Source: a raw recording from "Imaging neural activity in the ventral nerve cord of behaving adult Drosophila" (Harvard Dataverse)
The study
The authors open the dorsal thorax of adult female Drosophila and use two-photon microscopy to record nerve cord neurons while the tethered fly moves its legs on an air-supported ball.

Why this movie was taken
It is one whole trial of many, collected to assess the functional properties of Moonwalker Descending Neurons (MDN split-Gal4, VT44845-DBD; VT50660-AD). There is no control group. Left: x-z cross-section of the neck connective, cutting axons, which appear as spots; spots are not individually identified and may include other axons. Cyan, GCaMP6s (calcium); red, tdTomato (activity-independent); white, both. Shifts or changes shared by both colours suggest tissue motion, which is not corrected. 0.145 µm/px horizontally; depth scale unknown; fly's left/right unrecorded. Right: infrared side view, one snapshot per frame, synchronised within about 1 frame; computed yellow tint marks pixels that moved during that frame; black where video is missing (it covers 1.0-289.5 s). Steps and walking direction are not resolved. 300 frames, 0.968 s apart, 0-289.5 s; each image averages 2 scans, smoothed, with fixed contrast. Air puffs at 39.1 and 155.3 s; behaviour is otherwise spontaneous.

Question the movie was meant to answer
Does calcium in these axons change over the trial, and how do any changes relate in time to the fly's movements?

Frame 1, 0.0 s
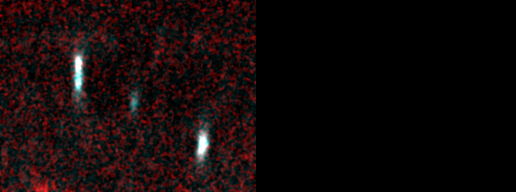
Moonwalker Descending Neurons carry a walking command from the brain through the neck connective to leg circuits in the ventral nerve cord. Other work identifies four MDNs, two on each side of the midline, whose activation makes flies walk backward (PMC13001486). When these neurons fire, calcium enters through voltage-gated channels and GCaMP6s brightens, then decays over a second or more, so the signal reports bouts of activity rather than single spikes. This trial asks whether that calcium changes during spontaneous leg movement and around two air puffs, with tdTomato as the check for tissue motion.

Here the connective holds two strongly labelled profiles about 18 µm apart across its width, probably MDN axons on opposite sides of the midline. Both carry GCaMP6s and tdTomato. The taller profile could contain two neighbouring axons, although depth blurring also stretches spots. A fainter profile between them shows mostly GCaMP6s; it may be a weakly expressing axon or one only partly in focus.

The axons are clearly labelled, but one frame cannot separate resting calcium from ongoing activity, since brightness also depends on expression and focus. The fly's behaviour is unknown because its video has not begun, so this serves only as a provisional starting point.

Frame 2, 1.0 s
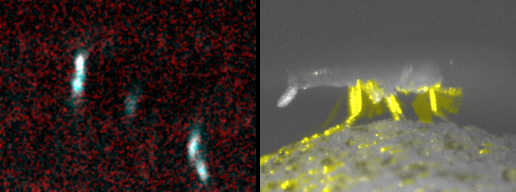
The fly is already moving its legs vigorously as its video begins: several legs and the ball's surface markings changed position within this one frame, so the ball is turning under the legs. This is spontaneous, about 38 s before the first puff. Whether it is forward walking, backward walking or something else cannot be read here, so it does not yet show an MDN command being carried out.

The leg activity probably also moves the nerve cord. One strongly labelled axon profile is now bent and partly displaced sideways by about 1.5 µm, in both GCaMP6s and tdTomato, while its partner barely shifts. Depth lines are scanned in sequence, so tissue moving mid-scan could bend one profile more than the other; the bend need not be a real kink or a second axon.

Both profiles look less saturated in tdTomato, leaving GCaMP6s relatively more prominent, but with this motion that is not evidence of a calcium rise.

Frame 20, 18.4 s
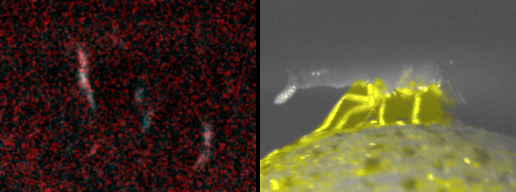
Calcium in the two strongly labelled axons, probably MDNs, fell and then rose again, roughly tracking whole-body stepping rather than leg movement in general. GCaMP6s was still high at 3.9 s, just after the fly stopped turning the ball, then faded until tdTomato dominated both axons by about 10 s. Over that period the forelegs kept moving while the middle and hind legs stayed largely planted, probably grooming. Because tdTomato persisted, tissue motion alone cannot explain the loss; falling calcium plus slow GCaMP6s decay fits.

All the legs were moving by 12.6 s with GCaMP6s still low, and it rebounded in both axons by 15.5 s as the ball turned rapidly. Now GCaMP6s is weaker again although vigorous stepping continues, so leg movement alone does not set the signal; the axons are also bent and dimmer, so motion blurs this comparison. The middle profile stays mainly GCaMP6s throughout, and may belong to another neuron.

The earlier caution at 1.0 s can be eased: calcium was probably elevated then. Walking direction remains unknown.

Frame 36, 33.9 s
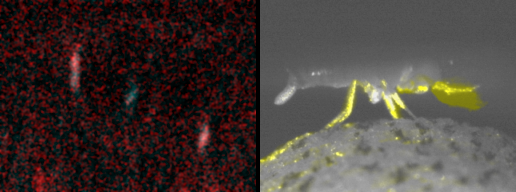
Both strongly labelled axons, probably MDNs, went through another bout of calcium entry and then returned to a low level before the first puff. By 21.3 s GCaMP6s had risen sharply in both, beyond their tdTomato, and it stayed high to about 27 s. By 29.0 s it had roughly halved against tdTomato, and by 31.0 s tdTomato dominated, a speed compatible with reduced firing plus slow indicator decay. The shared timing suggests common drive from the brain, coupling between the neurons, or both; in other work MDNs are joined by gap junctions and tend to fire synchronously (PMC13001486). The middle profile did not brighten alongside them, supporting a different identity or activity.

Legs were moving throughout the rise, but at 31.0 s calcium was low despite vigorous stepping and fast ball movement. This weakens the earlier link to whole-body stepping: the axons may be recruited only in some episodes, perhaps backward or turning ones, which is a guess. Now the ball is nearly still and the forelegs move off it ahead of the body, with calcium low.

The paired profiles at 31.0 s are probably tissue displaced between the two averaged scans, not extra axons.

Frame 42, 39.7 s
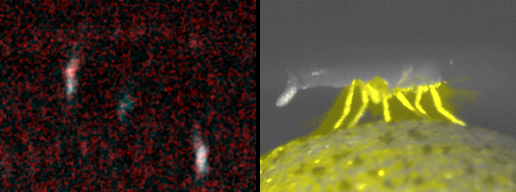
Calcium rises in both strongly labelled axons, probably MDNs, around the first air puff as the fly breaks from near-stationary foreleg movements into vigorous whole-body leg activity. GCaMP6s stayed low from 33.9 to 38.7 s while the forelegs swept ahead of the body, probably grooming, and then lowered over an almost still ball. This supports the view that foreleg movement alone does not recruit these axons.

The middle and hind legs start to move in the 38.7 s frame, which may include the 39.1 s puff. By 39.7 s every leg is moving, the ball is turning fast and GCaMP6s has risen against tdTomato in both axons, so tissue displacement alone is an unlikely cause. The middle profile does not brighten, so the rise is not general.

Mechanosensory input from the puff probably reached the brain and drove these axons, but one puff cannot exclude coincidence, nor can one-second frames show whether calcium or movement came first. Walking direction remains unknown.

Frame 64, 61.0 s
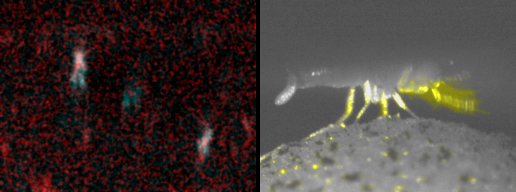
Both strongly labelled axons, probably MDNs, hold and then extend the calcium rise that began around the puff, before it wanes as the fly returns to foreleg movement. GCaMP6s stays well above its pre-puff level through vigorous stepping until about 46 s, then climbs to a peak in both axons near 51 s, about 12 s after the puff, without ever having returned to baseline. The legs keep the ball turning for nearly all of that climb, with only a brief slowing at 50.3 s. The puff may therefore have started a prolonged active state, or an internally driven bout may have been added to it; one puff cannot separate these.

At 54.2 s all three profiles are duplicated with the same offset, supporting whole-connective displacement between scans; the split makes each copy dimmer, though GCaMP6s relative to tdTomato is already falling. By 61.0 s that ratio is about half its peak but still about three times its pre-puff value, with middle and hind legs largely planted and forelegs moving ahead of the body, probably grooming.

GCaMP6s repeatedly favours one half of the taller profile that tdTomato does not, while both halves brighten and fade together. This is consistent with two neighbouring axons that differ mainly in reporter expression.

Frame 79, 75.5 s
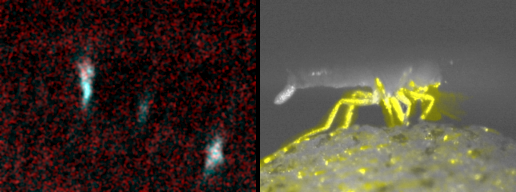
Both strongly labelled axons, probably MDNs, stay intermittently active across stepping, a pause and renewed stepping, with the largest rise as whole-body leg activity resumes. When the fly leaves its foreleg movements at 62.0 s and steps vigorously, calcium does not change at first, then climbs in both axons over the next three seconds and stays raised to about 68 s. It dips briefly near 69.7 s while the ball is still turning, recovers at 70.7 s, and is only slightly lower at 73.6 s, when the ball is nearly still and mainly the forelegs move.

By 75.5 s all the legs are moving, the ball turns and GCaMP6s has risen further against tdTomato in both axons. All three profiles have shifted together by about 2 µm, so the connective moved, but displacement alone should not favour one label. Stepping and calcium are thus loosely associated here, with a lag after the first onset and a dip during continuous stepping, so recruitment may depend on something beyond stepping, possibly direction. With no puff near, the drive is probably internal.

GCaMP6s again favours the same half of the taller profile, most strongly now, while the opposite profile shows no consistent offset between the two labels. That makes channel misalignment an unlikely cause and favours two neighbouring axons.

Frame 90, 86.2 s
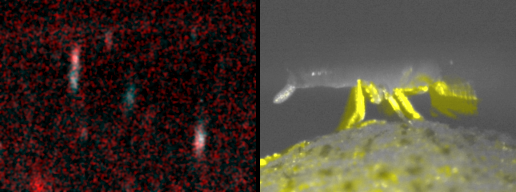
Both strongly labelled axons, probably MDNs, end this calcium bout while the fly keeps stepping. GCaMP6s is still strong at 77.5 s, fades against tdTomato by 79.4 s and stays low from 81.3 s onward, yet the legs move vigorously and the ball turns through 84.2 s. A fall over about two seconds fits reduced firing plus slow indicator decay. The profiles split or dim in both labels around 81-84 s, probably from tissue motion, but the middle profile keeps its GCaMP6s, so detection was not generally lost.

The axons were thus active as stepping resumed but not throughout it. Continuous stepping does not sustain their calcium, which fits recruitment in particular moments or walking modes rather than by stepping itself, though walking direction is unknown. By 86.2 s the forelegs sweep ahead of the body with calcium still low; the other legs and the ball are still moving, so this is not clearly grooming.

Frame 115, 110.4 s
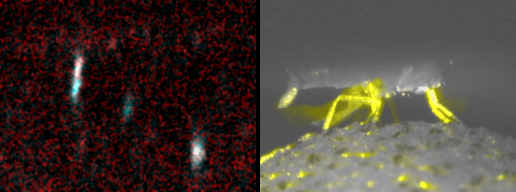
Both strongly labelled axons, probably MDNs, pass through two calcium bouts, one as stepping gives way to foreleg movement and one while the fly stands almost motionless. GCaMP6s stays low to modest against tdTomato from 90.0 to 98.8 s while the legs drive the ball, although splitting and dimming of the profiles at 93.9 s make that moment hard to judge. It then doubles by 99.7-100.7 s as the ball slows and the forelegs begin sweeping ahead of the body. During the foreleg movements that follow, probably grooming, it falls steadily to a low near 105.5 s.

Calcium rises again in both axons at 107.4 s and stays raised to 110.4 s. From 107.4 to 109.4 s all the legs are planted, the ball is still and the profiles are steady, so neither movement nor tissue displacement explains the rise. The middle profile does not brighten, so a general signal gain is unlikely. No puff is near, so the drive is probably internal.

Only at 110.4 s, about three seconds later, does a hind leg sweep back beneath the abdomen, whose tip also moves. Firing before the movement fits a command that precedes action, but the delay is long and could be coincidence. The movement itself could be hind-leg grooming, a postural adjustment or the start of backward stepping.

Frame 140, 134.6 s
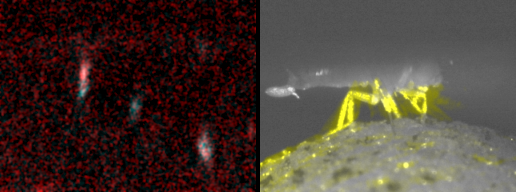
Both strongly labelled axons, probably MDNs, fall quiet, pass through a second bout of similar strength and fall quiet again while the fly carries on a long series of hind-leg movements. Calcium starts to fade from 111 to 113 s although all the legs step and turn the ball fast, and has dropped against tdTomato by 114.3 s. From then to 130.7 s the hind legs repeatedly extend toward the abdomen or ball while the forelegs stay largely planted, so grooming of the hind legs and abdomen now seems more likely than the backward stepping I offered at 110.4 s.

Within this bout GCaMP6s climbs in both axons from about 119 s, peaks at 123.9-124.9 s as high as at 110.4 s, then falls by 126.8 s. Near the start of the climb, between about 120 and 122 s, the abdomen changes from hanging about 40 degrees down to lying almost level, and it remains there. Hind-leg movement alone does not sustain MDN activity; the rise may accompany this change of posture or how the hind legs are used, which is a guess.

By 134.6 s fore-, middle and hind legs are moving and the ball turns again, yet GCaMP6s stays low to modest, another resumption of whole-body activity without evident recruitment so far.

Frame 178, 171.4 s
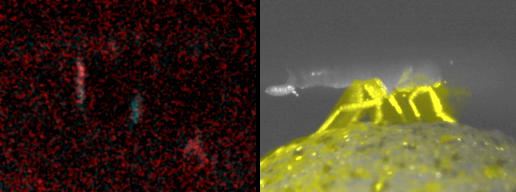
Both strongly labelled axons, probably MDNs, take up calcium twice, first while the fly stands still and then abruptly around the second air puff. From 139.4 to 142.3 s the legs barely move and the ball is still, yet GCaMP6s nearly doubles against tdTomato in steady tissue, so neither leg movement nor displacement explains the rise. It is highest at 143-144 s, as the legs start to move, so at least part of the firing preceded that movement. It fades over the following stepping and a halt with foreleg movement, and tdTomato dominates from 151 to 154 s, including during fast ball movement.

The puff at 155.3 s finds both axons quiet. By 155.8 s GCaMP6s relative to tdTomato has risen three- to fourfold in both, the steepest rise from one frame to the next so far, while the middle profile does not brighten, and the fly breaks into whole-body stepping. The resumed stepping just before, at 152 s, brought no rise, so movement alone is a poor explanation. Together with the rise at the first puff this makes a response to the puff likely; in other work MDNs receive input from neurons carrying mechanosensory cues (PMC7710706). Frames of one second still cannot show whether calcium or movement came first.

GCaMP6s stays high for about three seconds, is low again by 165.6 s and lowest near 171.4 s despite vigorous stepping. Motion dims the axons then, but the middle profile keeps its GCaMP6s.

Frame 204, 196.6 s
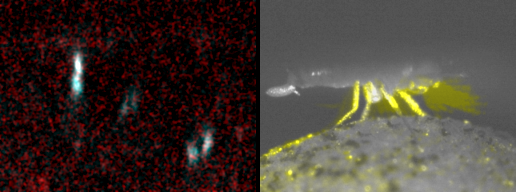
Both strongly labelled axons, probably MDNs, pass through a moderate calcium bout during stepping, fall quiet as stepping continues, then enter a stronger bout as the ball nearly stops. After the low state at 175.2 s, GCaMP6s starts to rise against tdTomato at 176-177 s, mostly while the legs turn the ball fast, and is raised in both axons from about 179 to 183 s. It remains partly raised at 184.0 s, perhaps through indicator decay, and is low at 187.8 and 192.7 s during equally vigorous stepping. Fast stepping therefore neither prevents nor sustains MDN activity.

Between 194.6 and 195.5 s, as the ball slows, GCaMP6s roughly doubles in the taller profile and climbs in its partner. By 196.6 s it is strong in both axons while the forelegs sweep ahead of the body, probably grooming or reaching. The opposite and middle profiles look doubled by tissue displacement, but the middle one does not brighten, so a general gain is unlikely. My earlier view that foreleg movement occurs with these axons quiet needs qualifying: recruitment may mark the halt itself, which is a guess. The second puff was 41 s earlier, so the drive is probably internal.

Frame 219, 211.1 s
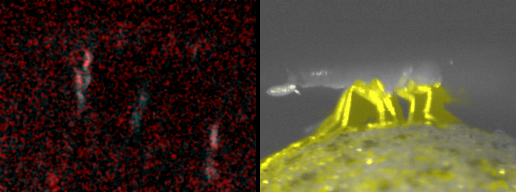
Both strongly labelled axons, probably MDNs, sustain their calcium bout for nearly eight seconds in all and then fall quiet. GCaMP6s is still strong at 199.5 s, when all the legs move and the ball turns, peaks in both axons near 200.4 s, and remains strong at 201.4 s, when the forelegs again sweep ahead of the body over an almost still ball. Because it grew rather than faded after 196.6 s, firing probably continued or recurred, so my guess that recruitment marks only the halt is too narrow. Doubling of all three profiles at 201.4 s indicates displacement of the whole connective.

By 203.3 s GCaMP6s has begun to weaken in both axons, and it falls clearly by 204.2 s, while the forelegs still reach forward and the other legs stay planted. The decline therefore begins before the next stepping seen, making stepping onset an unlikely cause. From 206.2 to 211.1 s tdTomato dominates both axons despite vigorous leg movement, another resumption without evident recruitment. Motion now distorts and dims the axons, but the falling GCaMP6s relative to tdTomato predates this, and the middle profile remains mainly GCaMP6s.

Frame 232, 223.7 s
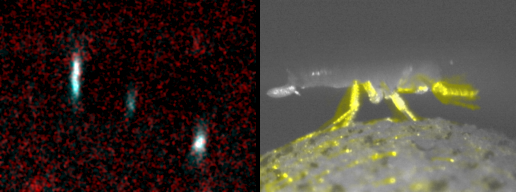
Both strongly labelled axons, probably MDNs, stay quiet through some nine seconds of vigorous stepping, then start a strong calcium bout as the fly switches to foreleg movement. From 211.1 to 219.8 s tdTomato dominates both while the legs keep the ball turning, extending the evidence that stepping alone does not recruit them.

GCaMP6s begins to rise in both axons by 221.7 s, when the ball is still turning fast, perhaps as a foreleg lifts. By 223.7 s it is strong, the forelegs extend ahead of the body, probably reaching or grooming, and the ball has slowed sharply. The rise therefore starts before the slowing is visible, so recruitment may accompany a command to change action rather than follow the halt; this is a guess, and walking direction at 221.7 s is unknown.

Steadier tissue sharpens the profiles, but the middle one barely brightens, so motion alone is an unlikely explanation. No puff is near, so the drive is probably internal.

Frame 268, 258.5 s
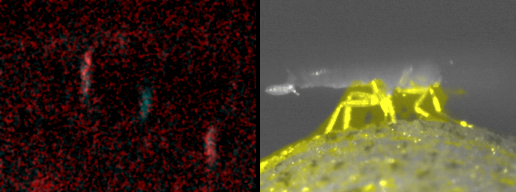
Both strongly labelled axons, probably MDNs, go through a second strong calcium bout before falling quiet by 241.1 s. The bout at 223.7 s first fades to about half by 227.5 s while the forelegs move over a still ball. As the fly resumes stepping at 228.4 s, GCaMP6s climbs again in both axons, peaking at 230-232 s above its level at 223.7 s. It stays raised through a brief pause near 234 s and wanes through renewed stepping, until tdTomato dominates at 241.1 s. The second climb is new activity, since indicator decay can only lower the signal.

A weaker shared rise at 243-248 s begins during stepping and outlasts it; displacement distorts the profiles then, but the ratio between the labels still shifts. At 252.7 s the fly repeats much the same behaviour as at 223.7 s, forelegs moving ahead of the body over a nearly still ball, yet GCaMP6s is low to modest. My guess of a command to change action is therefore weakened: neither this posture nor a halt reliably recruits MDNs, and stepping that resumes at 249.7 s brings no rise, unlike at 228.4 s.

By 258.5 s vigorous stepping has resumed with both axons quiet. They are dimmer in both labels, probably through motion, but the middle profile keeps its GCaMP6s.

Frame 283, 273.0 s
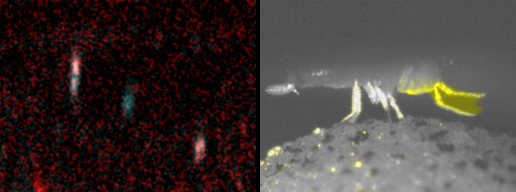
Both strongly labelled axons, probably MDNs, stay mostly quiet through vigorous stepping and then show a modest calcium rise as the fly moves toward another pause. TdTomato dominates at 261.4 s while the ball turns fast. At 263.4 and 265.3 s GCaMP6s favours only one half of the taller profile, the recurring asymmetry, so this is not clearly a shared bout. The ball slows by 265.3 s with the forelegs raised, yet both axons are tdTomato-dominated at 268.2 s.

By 271.1 s GCaMP6s has gained on tdTomato in both axons, with the legs moving over a slower ball. The middle profile does not brighten, though displacement splits it and the taller profile. At 273.0 s the signal is still partly raised while the forelegs move ahead of the body, probably grooming, and the other legs stay planted.

As at 221.7 s, the rise precedes the visible halt, lending limited support to recruitment around changes of action. However, slowing at 265.3 s brought no comparable shared rise, so the link remains inconsistent.

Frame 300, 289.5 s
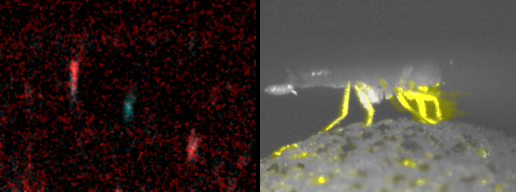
Both strongly labelled axons, probably MDNs, let their modest calcium rise fade and end the trial quiet, although the fly switches between stepping and foreleg movement several times. Whole-body leg movement at 275.9 and 280.8 s brings no strong GCaMP6s rise, although displacement distorts and dims the profiles at 280.8 s. Nor do the pauses at 278.8, 283.7 and 286.6 s, when the forelegs move ahead of the body over a slower ball, probably grooming; GCaMP6s is at most modest. By 289.5 s all the legs in view are moving and tdTomato dominates both axons, while the middle profile keeps its GCaMP6s.

These switches weaken the link to changes of action that I drew at 273.0 s, though weak or brief rises could be missed.

Across the trial, calcium does change, in repeated bouts largely shared by both axons. How much the ball moves does not predict them, but calcium tends to fall while only the forelegs move over a still ball. Both puffs were followed within about a second by a steep shared rise, which makes a sensory response likely, although each puff also set the legs going. Their known role in backward walking remains untested here because walking direction is unresolved.

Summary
Moonwalker Descending Neurons carry brain commands to leg circuits in the nerve cord; in other work their activation makes flies walk backward. Firing admits calcium, which GCaMP6s reports with slow decay. Two strongly labelled axons, probably MDNs on opposite sides of the connective and about 18 µm apart, were bright in both labels at 0.0 s. They then took up calcium in repeated bouts: near 15.5, 21-27, 40-56, 65-77, 100, 107-112, 124, 140-148, 156-159, 179-184, 196-203, 223-226 and 229-236 s, and more weakly near 245 and 271 s. GCaMP6s relative to tdTomato rose and fell almost identically in both (correlation 0.94), suggesting common drive or the gap-junction coupling reported between MDNs (PMC13001486). Between bouts tdTomato dominated them, often through vigorous stepping, as at 171.4 and 211.1 s. The fly meanwhile alternated whole-body stepping with near stillness, foreleg movements that were probably grooming, and a long hind-leg bout at about 110-131 s. Movement often displaced the connective, bending, doubling or dimming the profiles in both labels, so the balance of GCaMP6s against tdTomato was the safer guide.

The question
Calcium does change, and its clearest timing is to the puffs. The ratio rose about three- to fourfold within about a second of each puff, from 0.25 to 0.8 by 39.7 s and from 0.4 to 1.5 by 155.8 s, the second being the steepest one-frame rise of the trial. In two other trials of the same fly all five puffs were followed by similar rises. A puff response is therefore likely, but each puff also set off leg movement, and order within a second is unresolved.

Spontaneous bouts relate to movement only loosely. Calcium was on average the same with the ball still as turning fast. Some stepping onsets brought a rise (12.6, 228.4 s) and others none (164.6, 205.2, 257.5 s), so stepping onset alone does not explain the puff rises. At 107.4 and 140.4 s calcium rose in a motionless fly, 3 s before the next leg movement seen. While only the forelegs moved over a still ball, calcium was falling in about 70% of frames, and in about 80% in the two other trials. Cause and any link to backward walking remain open, because walking direction is unresolved.

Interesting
The taller profile has GCaMP6s favoured over tdTomato in one half in nearly every frame, clearly at 75.5 and 110.4 s. Both halves brighten together, and the opposite profile shows no such offset, so it probably holds two neighbouring axons with similar activity but different tdTomato expression. I am fairly confident that channel misalignment is not the cause, less so of two axons. Labelling single MDNs in different colours would test it.

The middle profile keeps its GCaMP6s at 211.1 and 289.5 s while the other two are quiet, barely follows their bouts and has little tdTomato. It is probably a different neuron, perhaps with tonic calcium or simply uneven reporter expression. I am fairly sure it behaves differently, but not of its identity. Tracing it to its cell body, with antibody staining for both reporters, would help.

The abdomen hangs about 40 degrees down until the hind legs sweep over it, then becomes almost level between about 120 and 122 s and stays so to the end. This is a single step, not a slow drift. Calcium climbs in both axons over the same seconds, but a link is a guess. Tracking abdominal angle against calcium across flies, then activating or silencing MDNs, would test it.

